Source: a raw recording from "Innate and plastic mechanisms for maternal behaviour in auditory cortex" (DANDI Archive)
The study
The authors image calcium in excitatory or inhibitory neurons of the auditory cortex of female mice while playing pure tones, recorded pup distress calls, and calls morphed to be faster or slower. They compare pup-naive virgins with females experienced with pups, and test the roles of experience and oxytocin.

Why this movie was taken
It is one of many recordings. Mouse NV103 (C57BL/6) is a pup-naive virgin female never co-housed with pups, a control for hearing calls under the microscope on three consecutive days; this is day 3. Prototypical pup calls, with the most common interval between syllables, were played; the label appears to list calls 71b, j5b and 61f. Sound times are not stored. One grey panel shows a calcium indicator (type not recorded) in excitatory neurons in vivo; a cell brightens as calcium rises with firing. The clip runs 0 to 58.62 s (230 frames, about 3.9 per s), an excerpt from raw frames 513-746 of 1220. A centred 5-frame running mean (1.3 s) and slight smoothing blur brief events; contrast is fixed, motion and bleaching are uncorrected, and fine flicker is photon noise. Scale and orientation are unknown.

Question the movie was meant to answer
Does the brightness of any excitatory cells change during the pup-call recording in this naive control, and if so, which cells and when?

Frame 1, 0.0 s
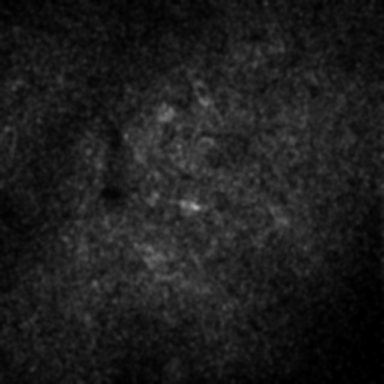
The tissue is auditory cortex of a living mouse whose state, awake or anaesthetised, is not given; its excitatory neurons receive sound-driven input from the thalamus and from neighbouring cortical cells. When such a neuron fires, voltage-gated channels admit calcium, the indicator binds it and the cell brightens; pumps and buffers then clear the calcium over roughly a second or so. In other work, sounds drive high firing in fewer than 5% of auditory cortical neurons at any instant in awake rats [PMC2214813], and pup calls recruit some neurons even in naive female mice [PMC5830453]. A few active cells in a female that has never lived with pups would therefore be no surprise.

At the start, most of the population looks quiet. Several somata show only as faint rings around darker centres, as expected if the indicator is kept out of the nucleus, within dim neuropil of fine dendrites and axons. Dark gaps among them are probably blood vessels. One compact, elongated structure stands out, with two bright spots and a thin process leaving one end; it is probably a small soma or a thick dendrite cut by the imaging plane. Its brightness may mean raised calcium or simply more indicator, and one frame cannot separate these. A fall in its signal would favour activity.

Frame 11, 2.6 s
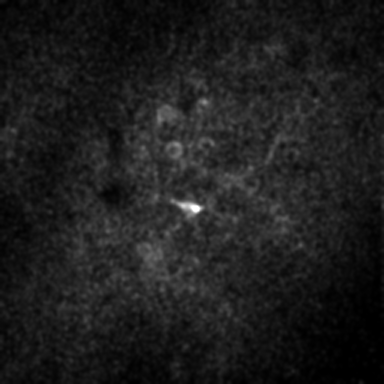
The compact cell probably fires here: its signal stays modest until about 2.3 s, then nearly doubles by 2.6 s, filling both the body and the tapering process at one end. A burst of spikes that opens calcium channels in soma and dendrite together would do this, and the joined-up shape now favours a small soma with a dendrite. A thin oblique process that leads away from the cell also appears by 2.6 s; since it lights up with the soma, it is probably one of the cell's own dendrites, filled with calcium by back-propagating spikes. The 1.3 s averaging blurs the true onset.

A second cell may be active just before. A small ring-shaped soma nearby brightens about threefold over its surroundings at 1.5 s, holds to 2.6 s and leads the compact cell, while a neighbouring ring and a larger soma change only slightly. A brief burst of spikes in that one soma would do this. Its abrupt onset also fits a momentary shift in depth, so I would call it a possible response rather than a sure one. Without sound times, a link to a pup call cannot be made for either cell.

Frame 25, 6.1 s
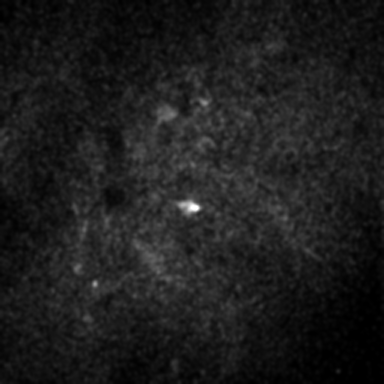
The compact cell's calcium peaks near 3.6 s and then declines, to under half by 6.1 s, as a burst ending near the peak and slower clearance by pumps and buffers would produce. Clipping at its bright end hides the start of this fall, but the paler parts of the soma and the tapering process dim steadily from about 4 s. By 5.6 s the process has nearly gone, and by 6.1 s the body shows separate bright and paler parts again. The oblique dendrite and a short branch below the soma are brightest at about 2.8 to 3.3 s and fade before the soma, as expected in thin branches, whose large surface for their volume lets pumps act fast.

The small ring-shaped soma dims by 3.1 s and has faded back to its faint outline by about 3.6 s, before much of the compact cell's fall. Far from both cells, a thin process and two compact spots brighten together from about 5.6 s. They could be stretches of one neurite taking up calcium of its own or a fibre drifting into focus. Slight tissue movement is likely, but most of the compact cell's change does not need it.

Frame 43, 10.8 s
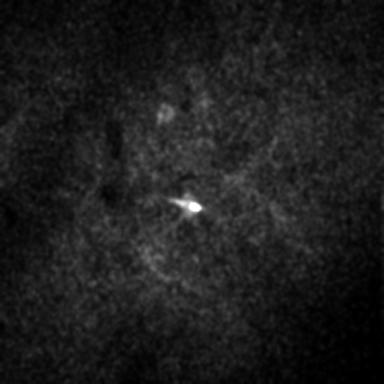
The compact cell probably fires twice more. Its signal falls to a low level by 6.4 to 6.7 s, about doubles to a brief peak at 7.4 to 7.9 s, and is low again by 8.7 s. It then creeps up slightly to 10.2 s and doubles by 10.8 s. Body and tapering process brighten together in both rises, as expected if spikes admit calcium into soma and proximal dendrites. The low phases between show that the cell's brightness is not constant.

The rise at 10.8 s is good evidence for activity. The larger ring-shaped soma farther away looks much the same from 10.0 to 10.8 s, and the fine processes that appear on both sides of the compact cell include the same oblique dendrite and lower branch that lit up with its first burst. They are more simply its own dendrites filling with calcium than neighbours shifting into focus. The distant thin process and its compact spots stay bright until about 6.9 s, while the compact cell is at a low point, and fade by about 8.7 s, so they follow a different course from the compact cell. No other soma shows a clear transient, and without sound times no rise can be tied to a call.

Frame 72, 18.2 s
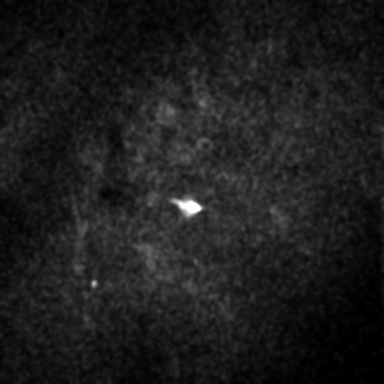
The compact cell probably keeps firing in repeated bouts, with calcium never falling back to the low level of 8.7 to 10.0 s. Its signal peaks near 11.5 s, when the whole body fills, drops to roughly half by 14.3 s, recovers to a smaller peak at 15.6 s, dips at 16.6 s and peaks again at 17.9 s, already easing by 18.2 s. Such swings fit fresh bursts arriving before pumps and buffers finish clearing calcium. The oblique dendrite and the lower branch reappear near both strong peaks, which suggests that spikes spread calcium entry beyond the soma.

The larger ring-shaped soma stays visible through the first dips and recovery to 16.9 s, then becomes fainter by about 18 s while another small ring shows nearby, so a slight change of depth probably accompanies the last peak. From about 17.2 s the distant thin process and compact spot light up in the same places as near 6.5 s. Their earlier brightening came while the compact cell was low, so they are probably a separate neurite, with calcium events of its own or drifting into focus. No other soma shows a convincing transient.

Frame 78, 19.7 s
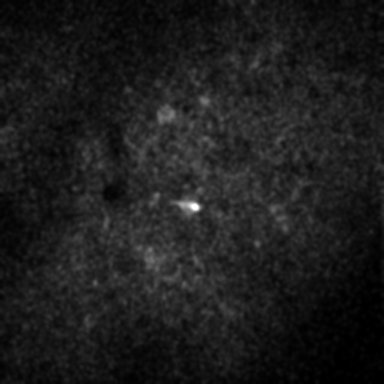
The compact cell is probably clearing calcium after its last burst, as pumps and buffers outpace influx. Its signal falls steadily from 18.2 to 19.7 s, until only one end of the soma is still very bright. The rest of the soma and the tapering process stay visible in place but much dimmer, which fits calcium falling within the same cell better than the cell leaving focus. The bright end is the one that also persisted in the earlier dips, so it may hold more indicator or less nucleus; clipping makes an overall fall look like shrinkage toward it.

Tissue movement still contributes. The distant thin process and compact spot fade mostly by 18.7 s, ahead of much of the cell's decline, and the small ring is lost soon after. The larger ring-shaped soma grows clearer by 19.7 s, while a short process and small spots appear elsewhere. This looks like a return toward an earlier depth rather than a new response, and no other soma shows a convincing transient.

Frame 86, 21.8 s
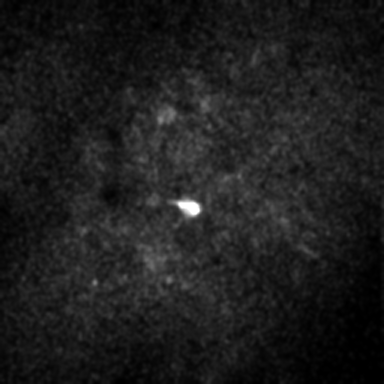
The compact cell probably fires another strong burst, after calcium from the last one had largely cleared. Its bright end keeps dimming to about 20.7 s, recovers slightly by 21.0 s, then most of the soma jumps to clipping by 21.5 s and stays there at 21.8 s. A fall lasting about 2.5 s followed by a rise within well under a second is the asymmetry expected when channels admit calcium quickly and pumps remove it slowly. The larger ring-shaped soma stays much the same throughout, so this is among the better evidence for real activity.

Depth still shifts somewhat: a small ring, clearest at 20.5 to 21.0 s, is lost as the burst appears, and faint thin processes emerge farther away. A faint strand below the cell is already visible by about 21.0 s, so it may be one of its dendrites or a passing neurite drifting into focus. No other soma shows a convincing transient.

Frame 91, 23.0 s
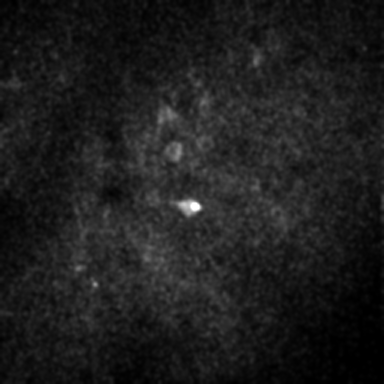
The compact cell is probably clearing calcium after its burst. Most of its soma stays at clipping until 22.3 s, then dims sharply by 22.8 s and slightly more by 23.0 s, to about two thirds of its peak, leaving only the usual bright end saturated. The paler soma and the base of its process keep their outline, as expected if calcium falls within a cell still in view. The drop is faster than the one after 18.2 s, which could reflect a shorter burst or some loss of focus.

A second soma probably becomes active as the first declines. The small ring-shaped soma that brightened near 2 s rises again from 22.0 s, to about four times its earlier level by 23.0 s, while the other small ring beside it is only faint. It is not the ring lost during the compact cell's last rise, so it gives no reason to doubt that burst. It looks more filled than before, so a slightly different slice may contribute. The distant thin process and its two spots also brighten again from 21.8 s. Soma and neurite start close together in time, which could be chance, shared input or a small shift in depth.

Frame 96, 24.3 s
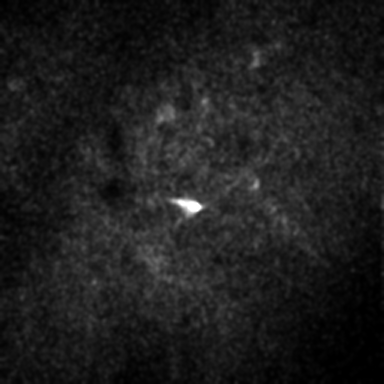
The compact cell probably fires again. Its signal changes little to 23.3 s, then climbs from 23.6 to 24.3 s, by nearly half, until most of the soma and the base of its process reach clipping. The strand below the soma and the oblique dendrite return by 23.8 to 24.1 s in the same places as in earlier bursts, as expected if spikes open calcium channels throughout the cell. The gain is uneven, with the lower corner of the soma staying pale, so a small change in focus may add to it.

The small ring-shaped soma meanwhile loses its signal, halving by about 23.6 s and returning to its faint outline by about 24.1 s. A decay over roughly a second fits calcium clearance after a brief burst, although loss of focus would look similar. On the far side, a compact spot near the oblique dendrite and a second small structure much farther away both brighten from about 23 s. They begin before the compact cell's rise and so are probably not driven by it. They may be other neurites with calcium events of their own, or fibres brought into focus.

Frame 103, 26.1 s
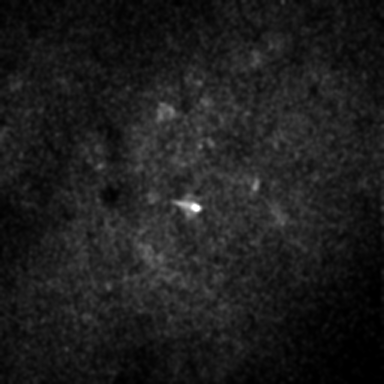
The compact cell is probably clearing calcium after its latest burst. Its signal holds near its peak to about 24.8 s, narrows by 25.1 s, shrinks to the usual bright end by 25.6 s and is down to less than two thirds of the peak by 26.1 s. The tapering process and paler soma keep their outline through the fall, as expected if pumps and buffers lower calcium in a cell still in view. The strand below the soma and the oblique dendrite beside the distant compact spot also fade by about 25.6 s, along with the soma, which supports reading both as branches of this cell.

The compact spot itself behaves differently. It stays bright while the cell dims, is strongest near 25.3 s and is still bright at 26.1 s, about three seconds after it first appeared; the second, more distant structure peaks earlier and has faded partly by then. These probably belong to other neurons, with longer calcium events or slow passage through the focal plane. A pale lobe above the soma and a diffuse patch farther away emerge late, so some movement continues. The larger soma persists without a convincing transient.

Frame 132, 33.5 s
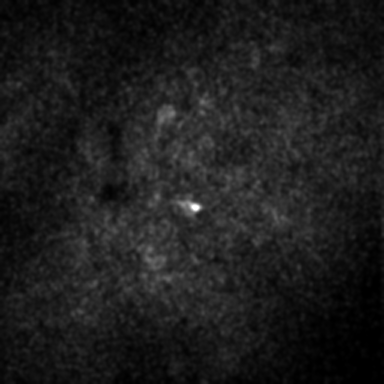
The compact cell probably has two bursts. Its signal falls to a low point near 26.6 s, rises by about half to a peak at 27.9 s, and drops again by 28.7 to 29.4 s. It then climbs gradually from 29.7 s to a broad peak near 31.5 s, holds to 32.0 s and is down to less than half by 33.5 s, when only its bright end and a faded process remain. Soma and tapering process brighten together in the second rise, and the slow climb suggests several smaller groups of spikes adding up before pumps and buffers catch up.

A small ring-shaped soma stays visible from 29.7 to 31.0 s as the cell brightens, so the rise does not depend on losing neighbours. The low points at 28.7 and 33.5 s look partly alike elsewhere too, with a similar tail-like extension on the larger soma, so a repeated depth may add to these dips. The compact spot that outlasted the last burst has largely faded by 27.4 s, over about a second, as slow clearance or defocus would produce. No other soma shows a convincing transient.

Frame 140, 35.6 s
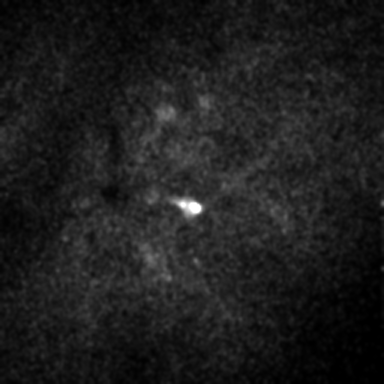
The compact cell probably fires another burst, after its calcium falls to a low point near 34.3 s. Its bright end dims slightly first, then body and tapering process brighten together from 34.6 s, climb to 35.3 s and reach about three times the low level by 35.6 s. Calcium entering soma and proximal dendrite would do this; a rise of about a second may be a sharper onset stretched by the averaging. Two clipped spots, at the usual bright end and the base of the process, flank a paler gap, which could be an indicator-poor nucleus.

The onset is good evidence for activity, because the small ring and larger soma stay much the same from 34.3 to 34.8 s. Both grow less distinct by 35.3 to 35.6 s, so a slight shift in depth may add to the later gain. The faint neurite that appears during the rise is the oblique dendrite again, in its usual place, and it brightens along with the soma, as spikes spreading into the dendrites would produce. No other soma shows a convincing transient.

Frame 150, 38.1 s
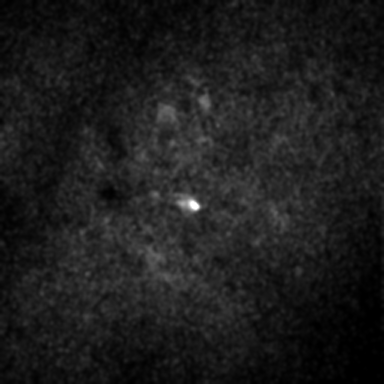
The compact cell probably reaches the peak of its burst and then clears the calcium. The paler gap between its two clipped spots fills by 36.1 s, and soma and tapering process stay bright together through 36.9 s, as continued influx into soma and proximal dendrite would produce. From 37.4 s the process dims, and by 38.1 s only the usual bright end is clipped, a fall of just over a second that pumps and buffers could produce.

The small ring-shaped soma is clear at 36.9 s, at the peak, so a high signal here does not depend on losing that ring. Focus still changes: a fine strand runs from the cell's underside one way at 36.1 to 36.3 s and another by 36.9 s, perhaps different dendrites. During the fall a pale arch appears above the soma and the larger soma turns from a ring into a filled, broader shape without much brightening. Defocus therefore probably adds to the process's loss. No other soma shows a convincing transient.

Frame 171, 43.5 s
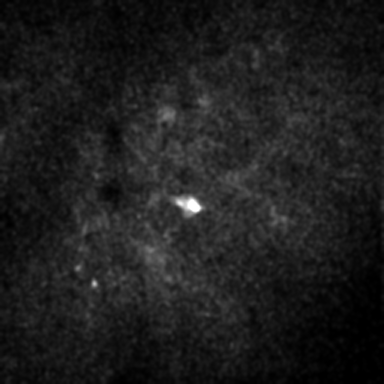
The compact cell probably falls quiet for about three seconds and then fires another strong burst. Its signal keeps declining to 38.9 s, as pumps and buffers would continue clearing calcium, and stays low to 42.2 s, easing slightly further, with the bright end and tapering process still in place. Soma and process recover by 42.5 s, and by 43.5 s the signal is more than three times the low level, with most of the soma clipped and the process base bright again. The oblique dendrite and lower branch return with it from 43.0 s, as expected when calcium enters the whole cell.

The distant neurite and its two compact spots light up while the cell is silent. They brighten together from 40.2 s, peak near 41.2 s, are dim by 42.5 s and are bright again at 43.5 s. Several stretches of one fibre rising and falling together suggest that it is a separate neurite, perhaps with calcium events of its own; drift into focus is the main alternative. Either way, similar views of it accompany both a low and a high signal in the compact cell, which favours real activity there. No other soma shows a convincing transient.

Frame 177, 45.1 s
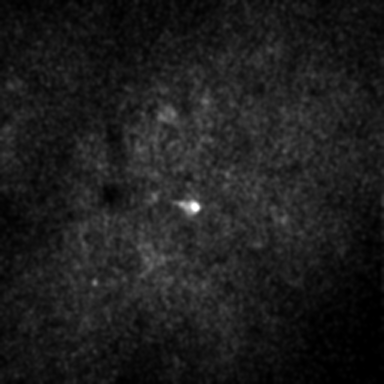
The compact cell is probably clearing calcium after its burst. Most of its soma is still clipped at 43.8 s, then the clipped area contracts by 44.3 s and more slowly to the usual bright end by 45.1 s, while the paler soma stays in view. The tapering process stays bright to about 44.0 s, shows as a longer, thinner point at 44.3 to 44.5 s, then dims, as falling calcium in soma and proximal dendrite would produce.

The early decline is reasonable evidence for calcium: the two distant compact spots hold steady and their nearby neurite grows clearer until 44.3 s, after the cell has begun to dim. A small ring is also visible at 43.8 to 44.0 s, while the cell is still bright. After 44.5 s the spots and neurite fade together, so defocus probably adds to the later fall, unless these neurites are losing calcium of their own. No other soma shows a convincing transient.

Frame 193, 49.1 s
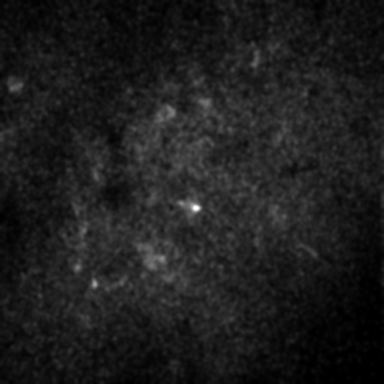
The compact cell probably has no new strong burst here, and its calcium stays low as pumps and buffers finish clearing the last one. Its overall signal drifts down by about a third between 45.1 and 49.1 s. By 47.1 s light spreads more evenly along the soma and process while the bright end weakens, and that end sharpens again by 48.6 s. That redistribution looks more like a different slice of the cell than firing, though a small burst cannot be excluded.

Two other somata brighten while the compact cell is quiet. A soma below it roughly doubles its signal from 46.6 s to a peak near 47.6 s and keeps a ring-like outline. A second soma, near the edge of the field, emerges over the same period and is more than twice as bright by 48.6 s. Either could be firing, with calcium rising in its cytoplasm around a dark nucleus. However, the larger soma regains its ring and distant neurites appear too, so a shift in depth could reveal them all together, and I leave both rises as possible calcium events. The distant spots and their neurite return from 48.6 s, this time with the compact cell low.

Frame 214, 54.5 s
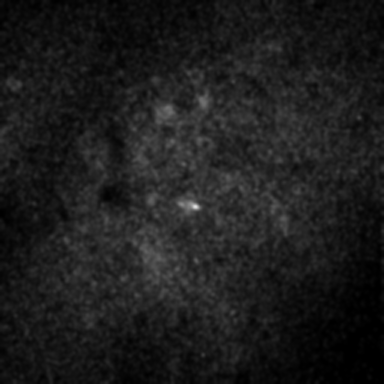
The compact cell probably has only a modest calcium rise near 51.7 to 52.7 s, about half above its low point at 50.4 s and far smaller than its earlier bursts. Its bright end dims by 50.4 s while the tapering process shows as a longer, thinner line. Soma and bright end then brighten by 51.7 s and stay raised at 52.7 s, as a few spikes would produce, before dropping by 53.2 s. By 54.5 s even the usual bright end is not clipped, so firing has probably not resumed strongly.

Tissue movement may explain part of this: the middle of the soma is slightly brighter at 54.5 s than at 49.1 s although the bright end is weaker, which suggests a different slice of the cell. The distant spots and their neurite fade by 50.9 s, and the soma below returns to its usual diffuse level by about 50.2 s. The soma near the edge of the field fades much more slowly, losing about half its signal by 52.7 s, which could be slow clearance after firing or gradual loss of focus. These different time courses do not suggest a single change of depth, but they do not prove activity.

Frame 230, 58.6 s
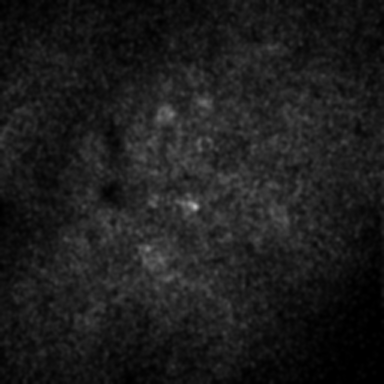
The compact cell probably fires one more, weaker burst, then clears its calcium to a low level. Its signal first dips to a minimum at 55.0 s, the lowest of the clip, then rises from 55.3 s to a plateau between 56.3 and 57.3 s, roughly half as bright as its strong bursts. Its process shows as a long, thin line during that plateau, as expected if calcium enters soma and dendrite together. The signal then falls by more than half, until even the usual bright end is well below clipping at 58.6 s.

The distant neurite and its compact spot brighten from 55.3 s, peak near 56 s and mostly fade before the cell does. Their course again differs from the cell's. A small ring grows clear as the cell dims; it was also clear at the 36.9 s peak, so its depth alone does not explain the low signal.

Overall, the compact cell and its dendrites probably have repeated calcium rises. A small ring-shaped soma brightened briefly near 2 and 23 s and two more somata near 48 s, less certainly because slight movement could contribute. Without sound times, none can be called a pup-call response.

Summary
Excitatory neurons of auditory cortex turn sound-driven and local input into spikes. Spikes open calcium channels, the indicator reports the entry, and pumps and buffers then clear the calcium. In this clip most cells stay dim, while one compact cell, probably a small soma with a proximal dendrite, has repeated calcium rises. It starts low, peaks at 3.6, 7.4 to 7.9, 11.5, 15.6, 17.9, 22.0, 24.8, 27.9, 31.5, 36.9 and 43.5 s, has a small rise near 51.7 s, and ends with a weaker one at 56.3 to 57.3 s. The strong peaks are at least three times the lowest levels; clipping hides their full size. Soma and process usually brighten together and fade over one to a few seconds. An oblique process and a branch below the soma light up with most strong peaks, and are probably its dendrites. A small ring-shaped soma brightens briefly near 2 and 23 s, two other somata rise near 48 s, and a distant neurite brightens seven times. Slight tissue movement is present and adds uncertainty, especially to the small changes.

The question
Yes, for at least one cell. The compact excitatory cell changes brightness, and probably its calcium, many times. Its surroundings away from its own branches look no more alike at its high moments than at other times, which argues against a shared depth change as the main cause. At 18.2 and 58.6 s, for example, the same small ring is visible nearby, yet the compact cell is bright in the first and weak in the second. A second cell, the ring-shaped soma, probably responds at about 1.5 to 2.6 s and 22.0 to 23.6 s, although its first event is abrupt enough to be a momentary shift. The two somata near 48 s are possible. Without sound times, none of this shows a pup-call response, and one excerpt cannot show that the other cells are unresponsive.

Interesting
1. The compact cell's peaks recur about every 2 to 4 s until about 32 s, then every 5 to 8 s and more weakly at the end. This could be repeated sound drive, spontaneous bursting or an unhealthy, overfilled cell. I am fairly sure of the recurrence and unsure of its cause. Sound times, silent recordings and cell-attached recording would test this.

2. One end of the soma stays brightest as calcium falls, as at 26.1 and 58.6 s. It could hold more indicator, lie away from the nucleus, or be an overlying dendrite or second cell. The pattern is clear, the explanation a guess. A depth stack with a structural marker and unclipped display would help.

3. A distant neurite with two compact spots brightens near 6.4, 17.9, 22.3, 41.2, 44.0, 49.7 and 56.1 s. Its parts rise and fall together but show no overall relation to the compact cell. It may be a separate fibre with calcium events of its own, though repeated entry into focus is not excluded. Fast volumetric imaging with a calcium-insensitive label could separate these.

